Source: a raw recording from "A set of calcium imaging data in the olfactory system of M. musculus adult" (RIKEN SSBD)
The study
In vivo two-photon GCaMP imaging of the adult mouse olfactory system (sensory neuron cell bodies, their axon terminals in olfactory bulb glomeruli, and mitral/tufted cells), comparing activity during nasal airflow and during odors at several dilutions.

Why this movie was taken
It is one trial of a series testing airflow at different rates (files at 50, 100, 200 and 300 are listed, probably mL/min). This is rate 300, field posterior1, trial 4: mitral/tufted cell dendrites in olfactory bulb glomeruli. The GCaMP variant is not recorded. Both panels show the same 509 x 509 µm field, 1.99 µm per pixel. Left: fluorescence (gray, fixed contrast, lightly smoothed). Right: dF/F against the mean of 0-9 s, 4 µm blur: black no change, red +30%, yellow +80%, white +150% or more, blue -25%, cyan -50%. There are 104 frames, 0.429 s apart, 0.0 to 44.2 s of a 45 s recording, as a 3-frame running mean. Stimulus times are not recorded; onset near 13 s is only inferred from sampled trials of the series, and the end is unknown. No motion or bleaching correction; detector offset not subtracted. Single sniffs cannot be resolved, and fast flicker or banding may be aliasing.

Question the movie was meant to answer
Does mitral/tufted dendrite calcium signal change during nasal airflow at this rate and, if so, where, when and in which direction?

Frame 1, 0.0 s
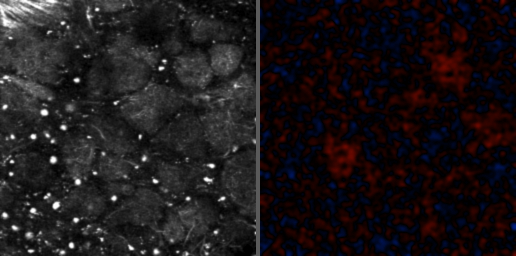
The mitral and tufted cells, the output neurons of the olfactory bulb, are near rest here, with weak ongoing calcium activity in a few glomeruli. Each GCaMP-filled rounded territory, roughly 60-120 µm across, is probably one glomerulus, where the apical dendritic tufts of many sister cells intermingle. In other work, the sensory axons entering one glomerulus come from neurons expressing the same odorant receptor. Their glutamate depolarizes the tufts, calcium enters and GCaMP brightens, while periglomerular and short-axon cells inhibit both the axon terminals and the tufts, within and between glomeruli. Many olfactory sensory neurons also respond to mechanical pressure, so airflow without added odor can drive this circuit. The trial asks whether flow at rate 300 excites or suppresses the tufts, and which ones.

The dendrites show only modest dF/F, mostly fine-grained noise around zero. A few glomerulus-sized patches sit slightly above their own 0-9 s average, one left of centre and others toward the upper right and right edge. Their matching size suggests shared tuft activity, perhaps breathing-driven or spontaneous, rather than a response to the stimulus. The small bright puncta scattered between and over the glomeruli are probably autofluorescent granules or labelled debris, since they barely stand out in dF/F.

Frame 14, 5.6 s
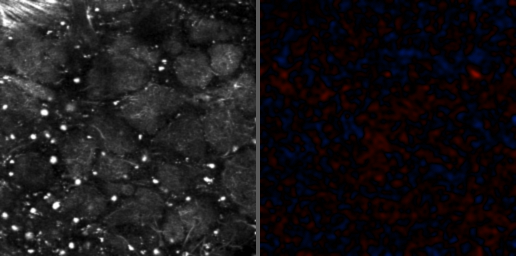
The mitral and tufted cell tufts are still in ongoing, pre-stimulus activity, with calcium rising and falling weakly glomerulus by glomerulus and no sustained trend. The tufts left of centre show this best: they start above their average, fall below it by 0.9 s, are still low at 2.6 s, rise again at 3.9 s and return to near baseline by 4.7 s. The upper-right glomerulus falls with them at first but does not join the later rise. Such local, separately timed changes fit shared input and coupling among sister tufts better than tissue movement or a focus shift. Breathing-locked drive remains possible, since undersampled sniffs could appear as slow waves.

At 5.6 s most tufts are close to baseline. A small spot brightens at the border between the two round glomeruli on the upper right, perhaps a juxtaglomerular cell or process, but one brief appearance is not enough to call it a response. These fluctuations set the level that an airflow response must exceed.

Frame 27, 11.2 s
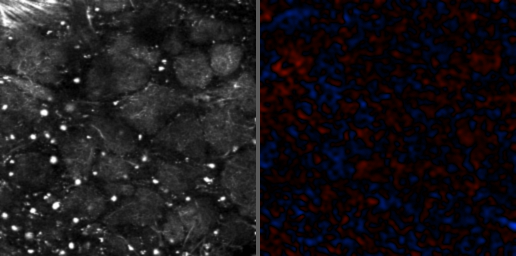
The mitral and tufted cell tufts are still fluctuating spontaneously, with no field-wide excitation or suppression before the inferred airflow onset near 13 s. The clearest change is in the upper-left glomerular territory and in the narrow wedge of tuft-like neuropil along the left margin below it: both begin to rise by 9.4 s, peak at 10.3 s at only about +7 to +10%, and are already weaker at 11.2 s, while the tissue just beside them stays at or slightly below baseline. A glomerulus right of centre in the lower half rises by about 5% at 6.4 s, falls back by 7.3 s and rises faintly again at 9.4-10.3 s, so these units do not share one time course. Brief bursts of sensory input or of coupled sister-tuft activity probably cause this.

The tissue shifts by only about 0.2 µm in plane, so displacement can explain little of the upper-left rise, although a small focus change cannot be excluded.

The juxtaglomerular spot seen at 5.6 s is gone by 7.3 s, which supports a passing event rather than a response.

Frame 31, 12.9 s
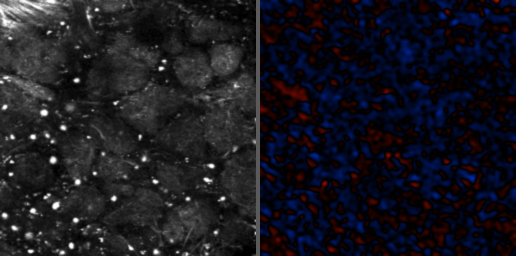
The mitral and tufted cell tufts lose some of their weak ongoing activity just before the inferred airflow onset, and no glomerulus shows a clear response. The upper-left rise fades by about 12.0 s, in line with a passing burst. The glomerulus just below and left of centre, already slightly raised at 11.2 s, peaks at 12.0 s at only about +6% and has mostly subsided by 12.9 s, so the tufts keep their separate timing.

From 12.0 s, much of the upper and central field slips 1-3% below baseline. This could be a lull in breathing-driven sensory input or broader inhibition, but the decrease crosses glomerular borders and the tissue is now displaced by about 0.4 µm, so a small tissue or focus shift is at least as likely.

The wedge of neuropil at the left margin brightens weakly again, from baseline to about +6% between 12.0 and 12.9 s. Its fine texture and its earlier rise together with the upper-left tufts suggest that it is itself a dendritic territory, so renewed ongoing activity could cause this as well as the shift.

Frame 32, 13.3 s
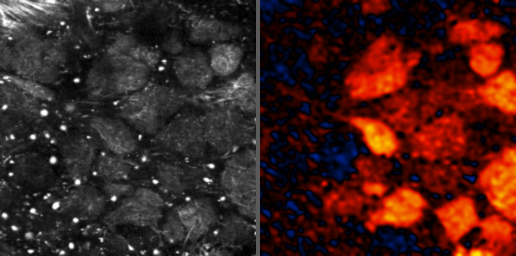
The mitral and tufted cell tufts switch abruptly from ongoing activity to strong, selective excitation, in keeping with the inferred airflow onset. Within one frame step about a dozen glomeruli, mostly in the central and right parts of the field, rise to roughly +20 to +55%. The running mean spreads a step over three frames, so the unsmoothed jump must be larger, and much of it probably happens within a single 0.43 s scan. Each response fills a glomerulus and stops at its border, as expected if sister tufts share input from one receptor type; tissue movement would not do this.

Sensitivity differs even between neighbours: of the two round upper-right glomeruli, the outer one reaches about +40% and the inner one barely +6%, while much of the left side stays near baseline. Airflow probably drives mechanosensitive sensory neurons whose glutamate excites these tufts, although trace odor in the air is possible.

A territory beside the strongly active elongated glomerulus left of centre dips by about 7%, perhaps through interglomerular inhibition, but it dipped as far spontaneously, so the change must persist to count. The left-margin wedge stays weakly positive.

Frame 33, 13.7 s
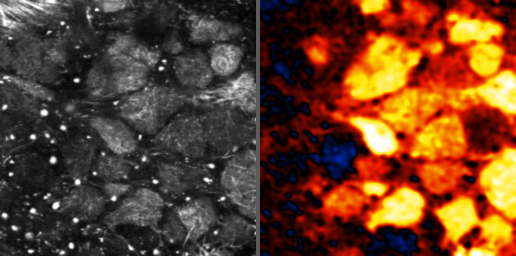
The airflow-driven excitation of the mitral and tufted tufts roughly doubles and recruits weaker units. The elongated glomerulus left of centre reaches about +130%, many others reach +80% or more, and the central glomeruli climb from about +20% to roughly +60 to +70%. Strong and weak units grow together, which suggests a shared onset with different gain, though the running mean would stretch even an abrupt step into a ramp. Continued sensory glutamate release and calcium accumulation probably drive the rise.

Selectivity survives: the inner round upper-right glomerulus now joins only weakly, and the glomerulus right of centre stays near baseline against a sharp border with its active neighbour. The faint rise between glomeruli may be periglomerular processes, passing dendrites or out-of-focus light.

The dip beside the elongated glomerulus deepens to about -11%, beyond its spontaneous range, and now fills a glomerulus-shaped territory. This strengthens the case for interglomerular inhibition, although loss of tonic input remains possible. A patch at the lower edge is also slightly negative, but it was so before onset and counts for less.

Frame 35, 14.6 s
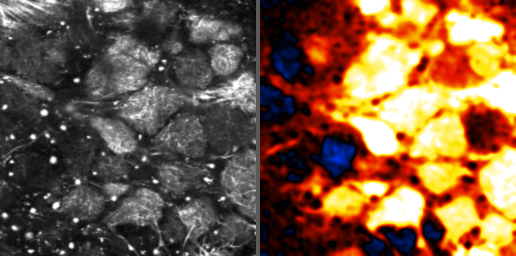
The mitral and tufted tufts now diverge in timing. The large upper-central and central glomeruli keep climbing to about +135 to +145% by 14.6 s (the map saturates near there), while the outer round upper-right glomerulus and the angular one at lower right peak near 14.2 s and have begun to fall. This revises the earlier reading of a shared time course differing only in gain. Receptor adaptation, presynaptic inhibition of sensory terminals or local feedback could end the early rises; slower recurrent excitation could sustain the later ones.

Fine processes leaving active glomeruli also brighten, notably those converging on the left of the central glomerulus and those below the lower-central one. These are probably dendritic shafts carrying activity away from the tufts.

Suppression deepens to about -16% beside the elongated glomerulus and begins weakly in patches at the left and lower edges. Its glomerular shape and persistence favour inhibition or lost tonic drive over movement. The glomerulus right of centre peaks only near +12%.

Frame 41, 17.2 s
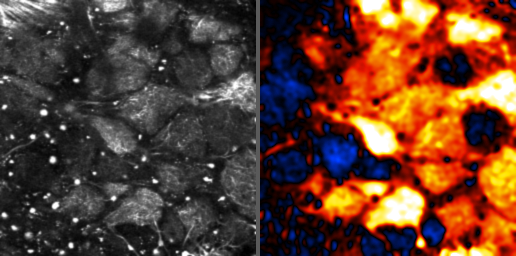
The mitral and tufted tufts move from peak excitation into selective decline while inhibition, or loss of tonic drive, spreads. The upper-central glomerulus is already falling by 15.0 s and the central ones follow, to roughly +50 to +60% by 17.2 s, whereas the elongated, lower-central and upper right-edge tufts stay near the top of the map. Saturation hides part of their decay: raw fluorescence in the elongated tuft is already falling. The late climbers have therefore not sustained their activity, which weakens my earlier suggestion of recurrent excitation. Sensory adaptation, presynaptic inhibition or the end of airflow could each cause the fall; the map cannot separate them.

The inner round upper-right glomerulus, weakly excited at 14.6 s, drops to about +10% by 15.4 s and to baseline by about 17 s. The one right of centre follows a similar course to slightly below baseline, the patch beneath the elongated glomerulus turns negative, and the wedge at the left margin swings from about +18% to -9%. Indicator decay alone would stop at baseline, so these units probably receive delayed inhibition that outlasts their drive, or lose tonic input; the tissue moves by less than 1 µm.

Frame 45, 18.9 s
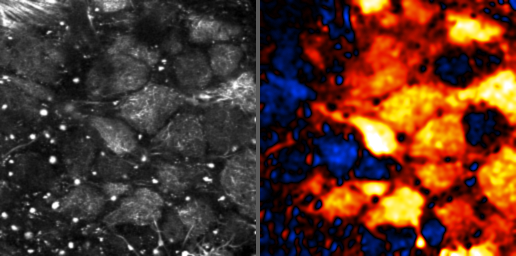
The mitral and tufted tufts continue to decay overall, but not in step. The lower-central and right-edge tufts leave the top of the map, one top-edge glomerulus fades from near +150% to about +30 to +50%, and the upper-central one also dims. Against this trend, the central glomerulus and, more weakly, its lower-right neighbour brighten again between 17.6 and 18.0 s and hold most of that gain. Passive indicator decay cannot explain a rise confined to glomeruli, so these units probably receive renewed sensory drive or relief from inhibition. This corrects the picture of a steady decline there, although undersampled sniffs could add slow waves.

The outer round upper-right glomerulus, among the first strongly excited, reaches baseline by about 18.0 s, with parts slightly below, so early excitation need not be sustained. Suppression persists in its inner neighbour, right of centre and beside the elongated glomerulus, but thins in the lower-left patch. Whether airflow continues is still unclear.

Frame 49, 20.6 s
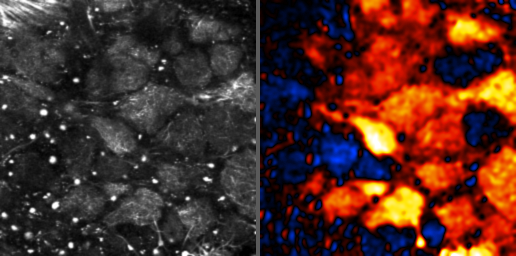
The mitral and tufted tufts resume their decay, and the renewed activity in the central pair of glomeruli proves short-lived. The central one falls from about +70% to +50% between 18.9 and 19.7 s and then levels off; its lower-right neighbour drops to about +30% by 20.6 s. While this pair fades, the lower-central, lower right-edge and angular tufts brighten briefly instead, peaking at 19.3-19.7 s, the first from about +92% to +110%, before falling again. Short fluctuations thus continue on top of the decay, but with different phases in different units. Changing sensory drive or local inhibition, or an undersampled breathing rhythm reaching glomeruli with different lags, would fit better than lasting relief from inhibition. The elongated glomerulus falls slowly and stays above +110%, and the upper right-edge tuft declines to about +85%.

The outer round upper-right glomerulus crosses below baseline over most of its area by 20.6 s, joining its suppressed inner neighbour. An early, strong response therefore gives way to suppression there, probably through delayed inhibition or reduced sensory release, although slow focus drift could contribute. Suppression beside the elongated glomerulus and right of centre persists without clearly deepening.

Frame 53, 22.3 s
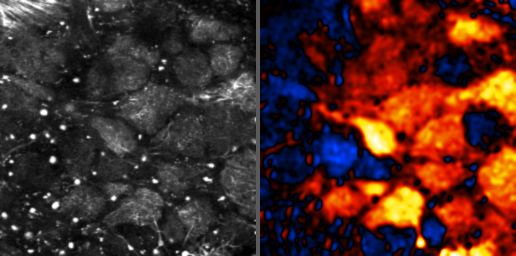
The mitral and tufted tufts keep drifting apart, with local rises set against a slow overall decay. The lower-right neighbour of the central glomerulus climbs from about +30% to +45-50%, while the upper-central glomerulus fades to about +20%. The central glomerulus rises slightly until about 21.5 s, then dims. The lower-central tuft makes the largest swing, from about +85% down to +65% at 21.4 s and back to about +85% at 22.3 s, with the lower and upper right-edge tufts dipping and recovering alongside it. A fluctuation of a few seconds therefore seems to be shared by some glomeruli but not all, so a common breathing rhythm alone does not explain it; glomerulus-specific sensory drive or changing local inhibition must shape it.

The outer round upper-right glomerulus recovers from below baseline to about +6% by 22.3 s, while its inner neighbour stays suppressed. Bleaching would not reverse, so this dip was probably transient inhibition or reduced sensory release. Suppression also persists right of centre, in the left-margin wedge and beside the elongated glomerulus, where it reaches about -22%. The upper-left territory slips slightly negative again from about 21.4 s.

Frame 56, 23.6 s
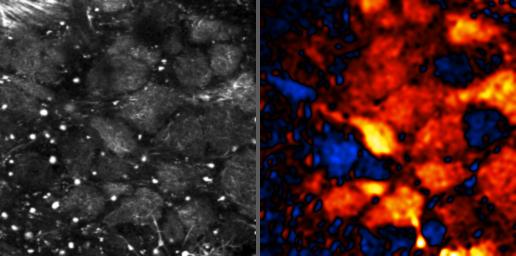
Many mitral and tufted tufts now lose calcium together, a faster fall than the slow decay before it. Little changes until 22.7 s. Then the lower-central glomerulus drops from about +90% to +50-55%, the lower right-edge one to about +30%, and the angular lower-right one to about +15%. The central pair also dims, ending its lower-right member's climb, and the elongated glomerulus starts a steady fall from about +100% to +85%. A shared drop about 10 s after the inferred onset could mark the end of airflow, but the small glomerulus between these units and the one left of the lower-central tuft hold. Glomerulus-specific adaptation, inhibition or an undersampled breathing cycle therefore remain possible.

The shaft and rounded knob below the lower-central glomerulus brighten from 23.2 s while its tuft fades, the knob passing the top of the map. Slow clearance would not raise them, so they are probably one tufted cell's dendrite and soma starting to fire again.

Suppression persists in its main units. The upper-left dip reverses to slightly above baseline, which argues against bleaching there.

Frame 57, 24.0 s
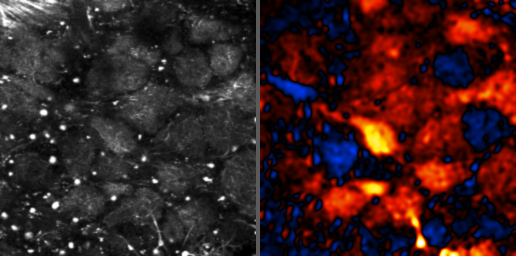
The mitral and tufted tufts lose calcium more broadly, extending the fall that began after 22.7 s. Within one frame step the lower-central glomerulus drops to about +30%, the lower right-edge one to about +15%, and the angular lower-right one to baseline. The central pair, the upper-central glomerulus and the upper right-edge tufts dim too. So wide a drop points to a loss of shared sensory drive. The same field drops at this moment in other trials of the series at rates 300, 200 and 100, which makes the end of airflow likelier than a chance trough in breathing.

The elongated glomerulus falls more slowly, to about +75%, and the small one below it and the unit right of centre in the lower half hold. They may receive longer-lasting sensory input or less inhibition. The knob below the lower-central tuft brightens further, and territories on the left side turn positive together, so some cells are excited as the shared drive falls.

The patch beneath the elongated glomerulus returns nearly to baseline, as expected if inhibition eases when its active neighbours quieten. Suppression nevertheless persists beside the elongated glomerulus, right of centre and in the left-margin wedge, and strengthens slightly in the inner round upper-right unit.

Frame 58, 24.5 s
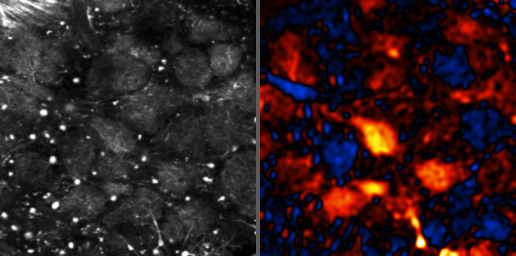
The mitral and tufted tufts now separate into two groups: most of those still falling reach or approach rest, while a few stay active. In one frame step the central pair fades to about +7%, the upper right-edge tuft and the top-edge one above the suppressed round unit drop to roughly +12 to +15%, and the lower-central one falls to about +20%. So steep a loss across many glomeruli fits withdrawal of shared sensory drive, with calcium clearance and indicator decay setting the pace.

The elongated glomerulus and the small one below it fall only slowly, to about +65 to +75%, and the units left of the lower-central tuft and right of centre in the lower half hold near +40%. Since all carry the same indicator, they probably still receive input or keep firing. The lower-central knob reaches its brightest level although its tuft is nearly at rest, which points to renewed firing of that cell.

Suppression eases slightly right of centre and beside the elongated glomerulus but is still present while most excitation is gone. The upper-left territory rises to about +20% and the lower-left ones to about +13%, all from below baseline a second or two earlier, perhaps released from inhibition or excited by the end of airflow.

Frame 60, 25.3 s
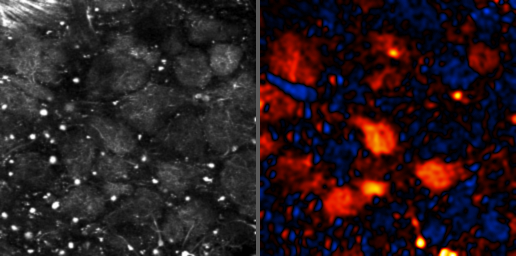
The mitral and tufted tufts are now losing airflow-driven excitation and suppression together. The central pair and the lower-central tuft reach baseline, and the upper right-edge tufts finish their decline. The elongated glomerulus continues its steady fall, from about +65% to +45%. The small units below it and the one to their right fade only slightly, so they probably still receive input. The lower-central shaft dims before its knob, as expected if a thin dendrite clears calcium faster than a soma.

Over the same 0.9 s, suppression right of centre and beside the elongated glomerulus lifts to within about 5% of baseline. So quick a recovery favours release from stimulus-linked inhibition, or returning tonic drive, over slow drift. Release is not general: the inner round upper-right unit, the left-margin wedge and a patch near the lower edge remain suppressed.

Other elements are excited as the drive ends. The upper-left territory holds about +25%, the outer round upper-right glomerulus rises to about +13%, and a soma about 10 µm across, beside the now silent right-edge tufts, climbs from about +35% to +85%. In other work some juxtaglomerular neurons fire at odor offset (PMC3578271), so these changes strengthen the case that airflow has ended.

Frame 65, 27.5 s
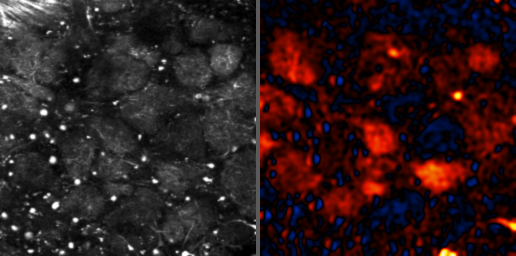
The mitral and tufted tufts settle slowly after the fast loss, each at its own pace. The elongated glomerulus and the small unit below it dim further, to roughly +30 to +40%, while the unit to their right stays near +40%, so it probably still receives sensory input or recurrent drive. The lower-central knob fades after its shaft and is nearly gone by 26.6 s, which fits the end of a brief burst in that cell.

Units suppressed during airflow now cross to the other side of baseline. The glomerulus right of centre rises to about +12% by 27.5 s, the territory beside the elongated one and the inner round upper-right unit reach about +5%, and the left-margin wedge returns to baseline. Its excited neighbour, the lower-right member of the central pair, instead dips to about -5% from 25.7 s. Rebound or returning tonic drive on one side, and lingering feedback inhibition on the other, would explain these opposite signs.

The soma beside the right-edge tufts stays near +100%, and a process at the lower right edge climbs from about +20% to near +100% by 27.5 s. Neither follows a nearby tuft, so both probably report cells excited after airflow.

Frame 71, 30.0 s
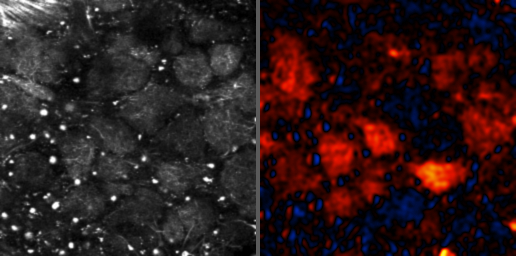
The mitral and tufted tufts return to local, separately timed activity instead of settling together. The clearest change is in the glomerulus immediately beside the elongated one, suppressed during the main response. At about +5% at 27.5 s, it climbs from about 28.3 s to +25% by 30.0 s, filling its territory. The left-margin wedge, also suppressed before, rises to about +19%, and the glomerulus right of centre reaches +17 to +19%. That three suppressed units all overshoot favours rebound after inhibition or renewed sensory input; a return of tonic drive alone would not obviously exceed baseline. The elongated neighbour strengthens slightly until about 29.2 s, then dims, so the pair does not share a time course.

The small unit below the elongated glomerulus fades to about +20%, while the unit to its right holds near +43%, which suggests continuing input. The central and lower-central tufts sit 3-6% below baseline, so recovery remains uneven.

The soma beside the right-edge tufts holds near +100% until about 28 s and then falls to about +20%, so its activity after airflow lasts roughly 4 s. The lower-right process weakens to about +60%.

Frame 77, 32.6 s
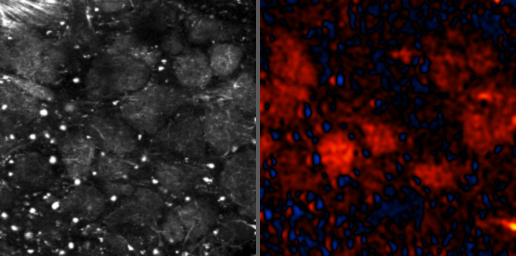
The mitral and tufted tufts lose their last strong activity left from the airflow response, while neighbouring units keep separate timing. The small glomerulus to the lower right of the elongated one holds near +45% until about 31.3 s, then falls to roughly +17% by 32.6 s. Such a late, quick drop after a plateau argues against slow indicator decay and suggests that sustained sensory or recurrent drive ended, or that local inhibition cut it off.

The elongated glomerulus dims to about +20%, but the unit beside it, suppressed earlier, strengthens to about +30%. Its activity is therefore more than a single brief rebound, and renewed sensory input is at least as likely. The formerly suppressed glomerulus right of centre stays near +15%, and the shallow deficits in the central and lower-central tufts ease, perhaps as breathing-driven tone returns.

The lower-right process brightens again from about 31.7 s to near +85%, without a matching change in the tissue around it, so it is probably a dendrite with its own renewed activity, although focus cannot be excluded at the field edge.

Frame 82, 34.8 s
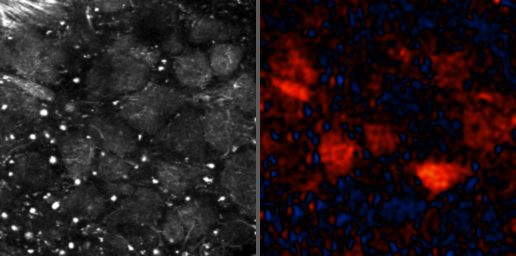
The mitral and tufted tufts show a new, isolated burst while most others quieten. The glomerulus right of centre in the lower half, which fluctuated before airflow and lost its plateau after 31.3 s, stays at +15 to +20% until 33.9 s, then climbs to about +33% by 34.8 s, filling its territory. This exceeds its pre-stimulus fluctuations of about 5%. Renewed sensory input, amplified by coupling among sister tufts, could drive it; simple rebound is less likely so long after the main loss. Because its neighbours do not follow, a field-wide breathing rhythm alone cannot explain it.

Meanwhile the elongated glomerulus and the unit beside it dim to about +12% and +22%, and the unit right of centre slips to +11%, so the activity after airflow is waning slowly in most units. The central tuft lies just below baseline.

The lower-right process loses its signal between 33.9 and 34.8 s while the left-margin wedge strengthens to about +20%. The tissue hardly moves in plane, so these opposite changes more probably reflect separate local activity than one shift.

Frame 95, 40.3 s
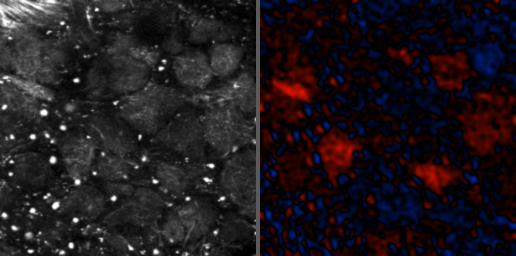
The mitral and tufted tufts end the isolated burst and return to weak, local activity. The glomerulus right of centre in the lower half peaks near +36% at 35.2 s, falls to roughly +20% by 36.5 s, weakens to about +13% by 39.5 s and recovers slightly by 40.3 s. This stepwise fall suggests fluctuating sensory or recurrent drive rather than indicator decay alone. The elongated glomerulus reaches baseline by about 38.6 s, while the unit beside it is still at about +23% at 37.8 s and +15% at 40.3 s, so the pair remains independent.

The outer round upper-right glomerulus slips below baseline from about 36 s and deepens to about -7% by 40.3 s, while its inner neighbour stays weakly positive. The dip fills one glomerulus, which points to local inhibition or lost tonic input more than bleaching, and it need not reflect airflow.

The soma beside the right-edge tufts lights up again in the same place: it appears by 35.2 s, peaks near +60% around 36.5-37 s and is gone by 39 s. As it was active after 24.5 s too, this is probably a juxtaglomerular cell firing in bouts rather than a structure passing through focus.

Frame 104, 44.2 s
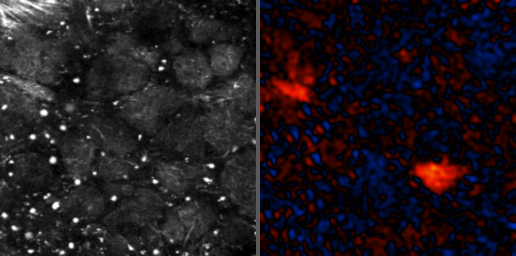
The mitral and tufted tufts end the recording in local, ongoing activity, dominated by a second burst in the glomerulus right of centre in the lower half. Its calcium stays near +15% until about 42.1 s, climbs to about +33% by 43.8 s and holds at 44.2 s, while its neighbours stay near baseline. Fluctuating sensory input amplified by sister-tuft coupling probably drives it; a repeat about 9 s after the first burst makes simple rebound from airflow less likely.

The unit beside the elongated glomerulus fades to about +7% from 41.6 s, and the unit right of centre that airflow had suppressed returns to baseline. The inner round upper-right unit fades only at 44.2 s, while its outer neighbour's dip eases around 41.6 s and returns, which argues against bleaching. The left-margin wedge also fades to about +12% and recovers to +23% without the tissue moving, so it probably follows its own ongoing activity.

Overall, near the inferred airflow onset many tufts were strongly excited and a few suppressed; most of this faded by about 25 s, about 10 s after it began.

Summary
Mitral and tufted cells send apical tufts into glomeruli, where glutamate from olfactory sensory axons excites them and local interneurons can inhibit them. Until 12.9 s the tufts fluctuated weakly, glomerulus by glomerulus, by a few percent. Between 12.9 and 13.7 s about a dozen glomeruli switched on almost as a step, and by 13.7-14.6 s many were above +100%, while a few others fell below baseline. Decay was uneven, with fluctuations of a few seconds on top: the outer round upper-right glomerulus responded early and was below baseline by 20.6 s, whereas the elongated one stayed strongly active. From 23.2 to 24.5 s most excitation collapsed, as if a shared drive had ended after about 10 s. Suppression then lifted over the next 1-3 s and several suppressed units overshot. A few cells and left-side territories were excited just after the drop. One glomerulus in the lower half held about +40% until 31.3 s and burst again near 35 and 44 s.

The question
Answered for this field, with limits. Tuft calcium changes in both directions. Excitation fills many central, right-sided and lower glomeruli (13.7 s). Suppression occupies the unit beside the elongated glomerulus from 13.7 s, reaching about -20%, then a wedge of neuropil at the left margin and, weakly, the inner round upper-right unit and the one right of centre by about 17 s. The change starts at 13.3 s, peaks around 14-15 s and mostly ends by 25.3 s. Glomerular borders, in-plane displacement below 1 µm and matching raw fluorescence argue against movement as the main cause. Two other trials at rate 300 repeat the same units, signs and times, which fits a timed stimulus. Single trials at 200, 100 and 50 begin at the same moment and recruit a similar area at 14.6 s, but by 17.2 s the area above +30% is about 40% of the field at 300, 35% at 200, 12% at 100 and 8% at 50. Rate therefore seems to set how long excitation lasts, and the map saturates too early to compare peaks. Stimulus times are missing, and trace odor and breathing remain possible.

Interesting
1. Some elements respond to the end of airflow. A soma beside the right-edge tufts, active at onset, rises again to about +100% from 24.5 to 28 s while those tufts rest; the knob below the lower-central tuft brightens near 24 s, and left-side territories turn positive together. The soma and knob do so in all three trials at 300 and in the one at 200, so focus drift is unlikely. Odor-offset responses are known in juxtaglomerular neurons (PMC3578271). Test with recorded flow of varied length.

2. The suppressed unit beside the elongated glomerulus and the left-margin wedge fluctuate most before airflow, dim during it and overshoot to about +20-30% afterwards. They may carry tonic activity that interglomerular inhibition silences. At 20-22 s the first falls by 15-20% at 300, about 10% at 200, 4-7% at 100 and 1-3% at 50; in other work stronger excitation likewise brings stronger suppression in subsets of glomeruli (PMC11908152). The dimming is fairly certain, its cause is not. Image sensory terminals and tufts together, and block GABA receptors locally.

3. One lower glomerulus outlasts the response and bursts twice, about 9 s apart. The plateau near +40% just after airflow repeats in all trials at 300 and is nearly absent at 100 and 50, but the burst times differ between trials. Strong flow may leave lasting recurrent or sensory drive. Test with long recordings without airflow, naris occlusion and faster imaging.

